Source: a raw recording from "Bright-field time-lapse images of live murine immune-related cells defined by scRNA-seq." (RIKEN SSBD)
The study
The depositors filmed single live mouse cells in bright field (Nikon Ti2-E, 20x objective), then isolated each with an automated cell picker and profiled it by single-cell RNA sequencing, which gave its type. One set covers three cell lines (T cell, leukemia, hematopoietic progenitor); the other covers primary peripheral blood mononuclear cells (CD4+ T, CD8+ T and B cells).

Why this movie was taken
It is one of many in the primary blood set, pairing a cell's live images with its sequenced type. This cell was assigned as CD4+ T. There is no label or reporter: grey levels are optical contrast and depend on focus. One focal plane, 30 frames, 1 min apart, 0 to 29 min. The field is a 32 x 32 µm crop, enlarged 4x from 100 x 100 pixels (0.08 µm per pixel as shown), with fixed contrast and no frames dropped or averaged. The crop appears re-centred on the cell in each frame (inferred), so travel across the dish cannot be read. No treatment, stimulus or control is recorded; medium, temperature and substrate are unknown.

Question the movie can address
What do the cell's outline, size and internal texture look like over 29 min, and do they change?

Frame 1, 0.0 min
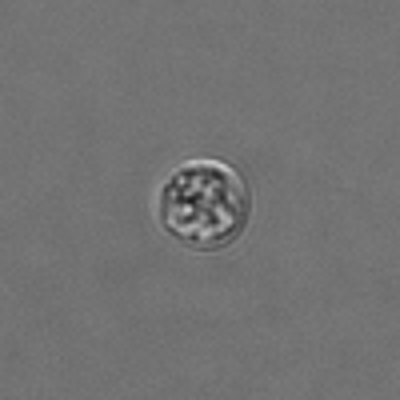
This is a single primary mouse CD4+ T cell, typed afterwards by its transcriptome because bright field alone cannot tell it from a CD8+ T or B cell. A circulating T cell of this kind is mostly nucleus: condensed chromatin packed inside a thin shell of cytoplasm holding a few mitochondria, the centrosome and small vesicles. Beneath the membrane, an actin cortex tied to it by ERM proteins, which stay largely active in resting leukocytes (PMC7073024), keeps the cell round and stiff in blood. Chemoattractants break that symmetry by briefly dephosphorylating ERM proteins at the future front (PMC7073024), so the cell polarises and crawls; antigen activation, known from other work, enlarges it over many hours. No stimulus is recorded here, so the movie asks how steady an apparently unprovoked cell stays over half an hour.

At the start the cell looks round and unpolarised. It is about 7 µm across, the size of a small resting lymphocyte, with no leading edge, uropod or bleb visible. A coarsely mottled, slightly angular body fills most of it and sits off-centre, leaving a smoother crescent along one side. The body is probably the nucleus with clumped chromatin plus overlying organelles. The crescent could be cytoplasm, but it lies roughly opposite the brightest part of the rim, a pairing that slightly oblique light gives any curved edge, so it may be shading instead. Smooth edges suggest an intact membrane, but viability is untested.

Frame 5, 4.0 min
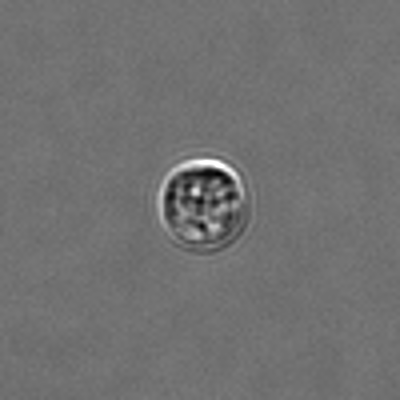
The T cell holds its round, unpolarised shape at about 7 µm while its interior presents a different pattern each minute. No protrusion persists. A slight corner on the outline around 2-3 min has smoothed out by 4 min, too brief and small to count as polarisation. An actin cortex under steady tension would keep the surface this round.

Inside, clumps seen at one minute cannot be matched to the next: a curved band crosses the cell at 2 min and is gone by 3 min. Chromatin motion in living nuclei is tightly constrained (PMC4560783), so wholesale rearrangement within a minute is unlikely. A loosely held cell may instead be turning far enough between frames to show new faces of its nucleus; a small tilt should have left clumps to follow. Mitochondria and vesicles moving over the nucleus could add to this, and the brighter rim after 0 min suggests a change of focus or height too. The smooth crescent narrowed within the first minute but stayed on the same side, opposite the brightest rim. If the cell is turning, that fixed side suits shading of a curved edge better than a cytoplasmic pole.

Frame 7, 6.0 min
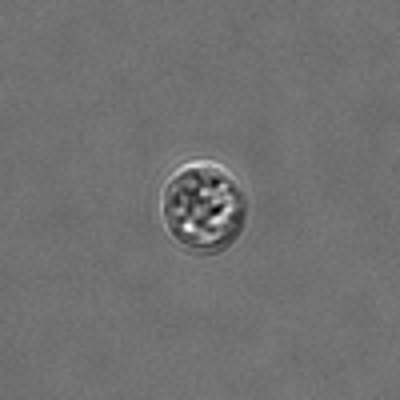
The T cell stays spherical and unpolarised at about 7 µm, so its cortex is still holding tension and nothing here looks like the start of crawling or spreading. The slight apparent narrowing goes with a fading bright rim, so it is more likely a focus change than volume loss.

The interior is again redrawn each minute. Pale patches line one side of the mottled body at 5 min, and a pale band lies on that side at 6 min, but its clumps are different and the two views are no more alike than views taken many minutes apart. The band need not be a structure that persisted, because it runs along the flank opposite the bright rim, beside a dark edge at 5 min that becomes a smooth grey crescent by 6 min. This is where the crescent lay at 0 min. Shading at a curved edge would hold that position whichever way the cell turned, whereas a cytoplasmic pole would have to keep the same orientation.

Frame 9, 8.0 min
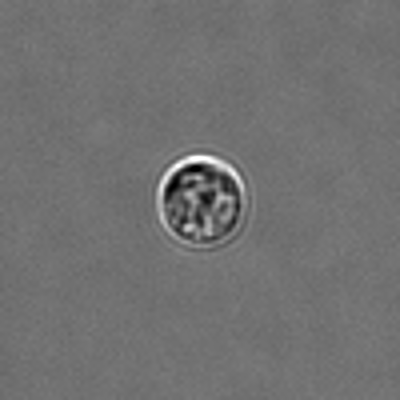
The T cell keeps its tense, spherical resting form, still about 7 µm across, with no leading edge, uropod or bleb by 8 min. The width it seemed to lose by 6 min returns as its rim brightens again, so that narrowing was probably focus and the cell shows no sign of swelling or shrinking.

The smooth crescent beside the mottled body thins at 7 min and is hard to see by 8 min, as the rim brightens. It was broad at 0 min, when the rim was weaker, so its visibility probably depends largely on how the cell sits relative to the focal plane rather than on how thick the cytoplasm is. Bobbing of a loosely held cell could do this, but so could stage drift.

Inside, the pale band of 6 min gives way to scattered patches at 7 min and a pale loop by 8 min, with no clump that can be followed. Turning of the cell through a large angle, moving organelles and refocusing all remain possible.

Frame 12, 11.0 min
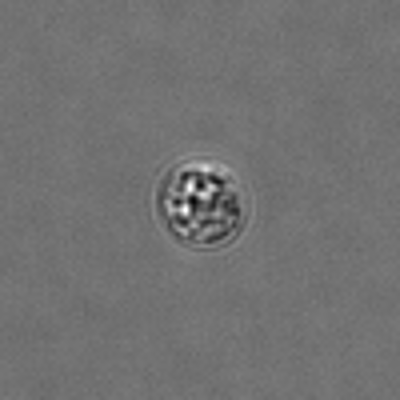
The T cell remains an unpolarised sphere about 7 µm across. A blunt corner shows on one flank at 9 min and is no longer evident at 10 min; with no protrusion or bleb by 11 min, its cortex shows no sign of the loosening that precedes crawling.

Its contents keep presenting new patterns. The pale loop seen at 8 min is lost by 9 min, and although dark clumps lie near the middle at both 10 and 11 min, the two views resemble each other no more than views many minutes apart, so the clumps may be different structures. A cell turning through a large angle each minute would do this, as could organelles streaming over the nucleus.

The edges behave differently from the contents. A smooth crescent returns at 9 min and becomes a dark edge at 10 min on the flank where it has lain before, and the pale margin opposite it at 11 min is where the rim has been brightest since the start. A cytoplasmic pole would swing around with a turning cell; margins that keep one direction while the interior is replaced are more likely shading at the cell's curved edge. The rim fades meanwhile, so refocusing probably contributes to the crisp clumps at 11 min, which are not evidence of chromatin condensing.

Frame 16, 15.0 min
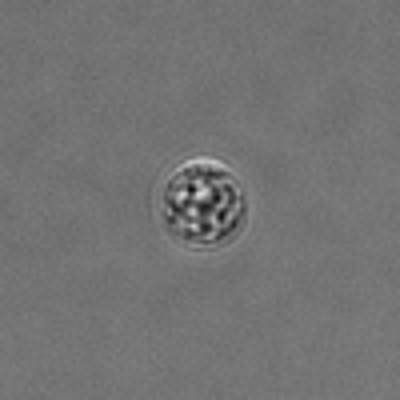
The T cell is still a resting, unpolarised sphere about 7 µm across, so its cortex has kept its shape through the first half of the recording. One flank looks slightly uneven at 12 min but is smooth again at 13 min; with no protrusion or bleb following, it does not amount to a start of polarisation.

The nucleus and overlying organelles still show no clump that can be followed. A dark patch lies near the centre at both 14 and 15 min, but the pale spots around it differ and the overall patterns are no more alike than chance, so it may not be the same structure. A small tilt should leave recognisable clumps, which favours a larger turn of the cell, organelle movement over the nucleus or a focus change.

The cell's edges stay put meanwhile. A pale cap remains on the side where the rim has been brightest since 0 min, and a dark crescent opposite it, clear at 12-13 min, thins by 15 min. A cytoplasmic pole should shift with a turning cell, so these paired margins are probably mostly refraction at the curved edge.

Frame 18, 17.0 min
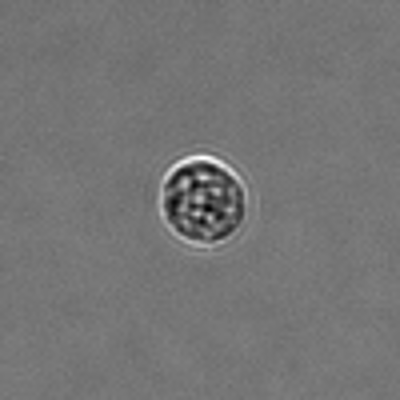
The T cell stays in its compact, resting form at about 7 µm across, its cortex still resisting any large change of shape. By 17 min the flank beside the pale cap looks slightly flattened, giving the outline a blunt corner. Without a protrusion it is not polarisation. A local difference in cortical tension or a tilt of a not quite spherical cell could produce it. The corners at 9 and 12 min also lay on this side, however, where the bright cap passes into the darker margin, so shading at that junction may exaggerate a small irregularity.

The nucleus and its overlying organelles again present new patterns. Dark patches lie near the centre at 15 and 16 min and near one edge at 16 and 17 min, but the whole patterns match no better than chance, so persistence of any one clump is not established. A change this complete within a minute is too much for a small tilt and unlikely for chromatin itself; a larger turn of the cell or moving organelles fit better. The rim brightens around the whole cell at 17 min, so refocusing probably contributes too, and the darker interior need not mean denser chromatin.

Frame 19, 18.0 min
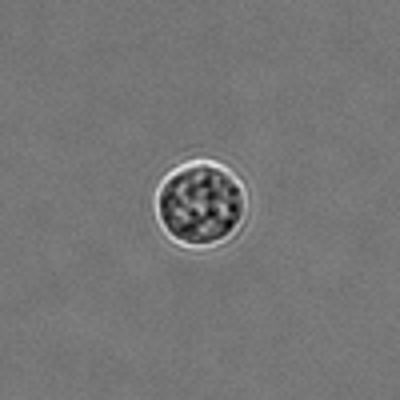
The T cell stays a compact, unpolarised sphere of about 7 µm, but the flattened flank seen at 17 min is still there at 18 min, on the same side and ending in a blunt corner. It has therefore lasted longer than the earlier irregularities. A patch of cortex under slightly different tension, or a firm nucleus pressing against a thin cytoplasmic shell, could hold such a facet. With no protrusion growing from it, it is still not polarisation.

The interior nevertheless rearranges as fully as before, and three dark spots now line the edge near that corner. A real facet should travel with a turning cell, so a corner that stays while the contents are replaced means one of two things: organelles moved beneath a fixed cortex, or the corner is partly shading at a flank where corners have appeared before. The spots could be chromocentres, the heterochromatin clusters typical of mouse nuclei, or organelles in the peripheral cytoplasm. The rim is more even and the pale cap weaker, so a focus or tilt change may simply have revealed them.

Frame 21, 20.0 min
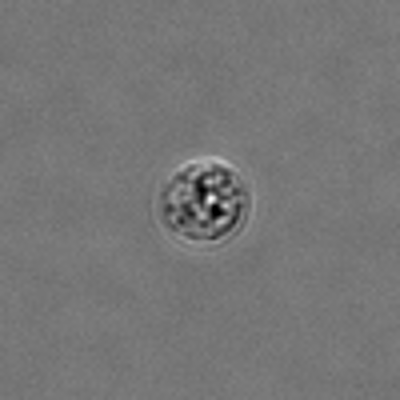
The T cell returns to a smooth, round, resting outline, about 7 µm across and still without a protrusion or bleb. The facet seen at 17-18 min is no longer evident at 19 min and does not return at 20 min, so it was short-lived like the earlier irregularities. A brief dip in cortical tension could relax this way, but a small roll could equally carry a blunt corner out of profile, so I would no longer favour a stable facet pressed out by the nucleus.

The three dark spots near that corner also lose their arrangement by 19 min, where an elongated pale patch lies near the same edge. By 20 min a compact bright spot sits close to the cell's middle, between strong dark clumps. It could be a refractile vesicle or lipid droplet over the nucleus, or a gap between chromatin clumps; whether it is the earlier patch carried inward cannot be told. The rim fades markedly at the same time, so a focus shift probably sharpens this contrast, which is not evidence of chromatin condensing or of activation.

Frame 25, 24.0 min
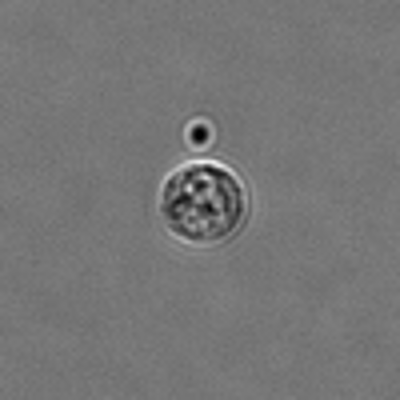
The T cell stays compact, round and about 7 µm across while a small particle passes it without a lasting attachment. The particle is already separate, about 13 µm centre to centre, at 21 min. It overlaps the cell's outline at 22 min, lies at the opposite edge and looks much fainter at 23 min, when the cell probably covers part of it, and stands just clear at 24 min. If it is the same particle throughout, it changed sides within one minute, a shift of about 7 µm relative to the cell, but whether it went over, under or around was not caught, and overlap in one plane does not prove contact. It was neither shed by the cell nor engulfed, and the bump at 23 min is not a bleb. It could be a platelet, common in blood-cell preparations, or debris; its contrast cannot identify it.

The outline turns uneven on one flank at 23 min but is round by 24 min, so the encounter provokes no lasting polarisation. Because the crop follows the cell, either partner may have moved. By my estimate, Brownian motion could carry such a particle several micrometres per minute and turn an unattached 7 µm cell by roughly 40 degrees about each axis, enough to help explain the changing interior without active reorganisation.

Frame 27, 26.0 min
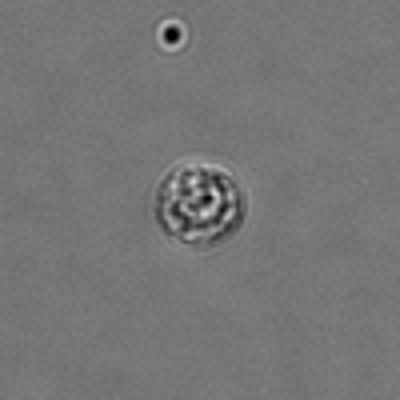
The T cell stays a resting, unpolarised sphere about 7 µm across as the small particle leaves it, so contact has produced neither capture nor any visible delayed response. Their centres separate from about 5.5 µm at 24 min to 7.5 at 25 and nearly 14 at 26 min, with no visible tether. The uneven steps fit diffusion or slow flow of unattached bodies, although only their relative movement can be read.

The cell's contents are redrawn again. Small dark spots around a bright one near one flank at 25 min are gone by 26 min, when curved bands run roughly parallel to the cell's edge. These could be peripheral mitochondria or the nuclear margin, but fringes from the curved surface are also possible. The cell's rim fades while the particle's contrast hardly changes. This makes whole-stage focus drift a less complete explanation than I implied earlier: the cell itself may have bobbed or tilted, unless the particle also changed height.

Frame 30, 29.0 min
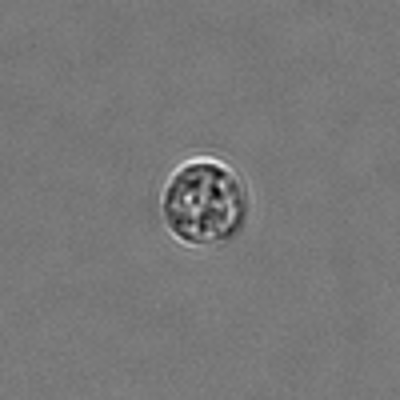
The T cell ends as it began, a compact, unpolarised sphere about 7 µm across with no protrusion or bleb. Half an hour without lasting spreading or crawling fits a quiescent cell under cortical tension. Other recordings in this set show a CD4+ T cell and a B cell elongating and putting out processes, so the preparation does not force every cell to stay round. This cell may still have been unstimulated, unattached or unhealthy, as viability remains untested. Its dark body looks slightly narrower at 29 min as the rim brightens, the reverse of the pairing I used at 6 min. Rim brightness therefore does not predict width simply, and neither shift shows a volume change.

The curved bands of 26 min break into fine speckle by 27 min, so they were not a stable nuclear margin or mitochondrial ring. Dark clumps lie on one flank from 27 to 29 min, but the patterns around them match no better than chance, so they cannot be taken as one persisting structure.

The particle draws only about 2 µm farther away by 27 min and 0.5 µm by 28 min, yet its second step is about 2 µm, mostly sideways, so it has not slowed to a stop; it is out of view by 29 min. Uneven, sometimes sideways steps fit diffusion, but since 21 min every step has also had a component in the same direction past the cell, so a slow relative drift probably adds to it.

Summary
A circulating CD4+ T cell is a large, compact nucleus in a thin cytoplasmic shell, held round by an actin cortex under tension. From other work, chemoattractants loosen that cortex by brief dephosphorylation of ERM proteins, so the cell polarises (PMC7073024). Nothing of that kind appears here: from 0 to 29 min the cell stays about 7 µm across, with no leading edge, uropod or bleb. Slight corners or uneven flanks appear at 2-3, 9, 12, 17-18 and 23 min, and each smooths out within a minute or two. The mottled interior, probably clumped chromatin plus overlying organelles, is redrawn every minute: consecutive views are no more alike than views many minutes apart. A large turn of a loosely held cell, organelle movement and focus change could each contribute, and the movie cannot separate them, but small tilts alone do not fit. The bright cap keeps one direction throughout, with a darker margin roughly opposite, so they are probably shading rather than a cytoplasmic pole. From 21 min a small particle approaches, overlaps the cell's outline at 22-23 min, then leaves without capture or lasting visible response. The cell's behaviour fits quiescence. Other cells in this set elongate and put out processes, so the preparation does not hold every cell round, but this one may have been unattached, and its viability is untested.

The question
The movie answers the question partly. It is clear on outline and size: the cell is round and about 7 µm across at 0, 8, 20 and 29 min, with no lasting trend. The clearest departure is the flattened flank at 17-18 min, gone by 19 min. Small apparent width changes come with changes in rim brightness, not always in the same sense, so they do not show volume change. Texture clearly changes in appearance, from coarse mottling at 0 min to a pale loop at 8, fine spots at 17, a central bright spot at 20 and another pattern at 29 min. Whether the contents themselves rearranged is not answered, because one unlabelled plane per minute cannot separate that from turning or focus.

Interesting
1. The interior pattern is lost within a minute while the outline holds. An unattached cell this size should turn by roughly 40 degrees about each axis per minute by Brownian motion alone, which would show new faces of an unchanged nucleus. Mitochondria and vesicles moving over the nucleus could do it too. I am confident of the complete change, but not of its cause. From 25 to 26 min the cell's rim fades while the particle's contrast holds, so stage focus drift is not the whole story. Rapid z-stacks with DNA, mitochondrial and surface-bead labels would separate these, and ATP depletion should spare passive turning.

2. The outline flattens briefly, most clearly at 17-18 min. A local dip in cortical tension could do this, as could a slightly non-spherical cell turning in profile. Several of these corners, at 9, 12 and 17-18 min, fall on the same flank, where the bright cap meets the darker margin. That would be odd for a freely turning cell and suggests shading contributes, so my confidence in an active cause is low. Three-dimensional membrane and actin imaging, with and without myosin inhibition, would test it.

3. The particle reaches the cell, is on the other side a minute later, and leaves. If it is a platelet, the encounter suggests weak adhesion between two unactivated cells, but it may be debris or merely pass above or below. I am fairly sure it did not stay attached, and unsure that it touched. Its steps are uneven but mostly in one direction, as in diffusion on a slow drift. CD41 staining and z-stacks would identify it and show contact.

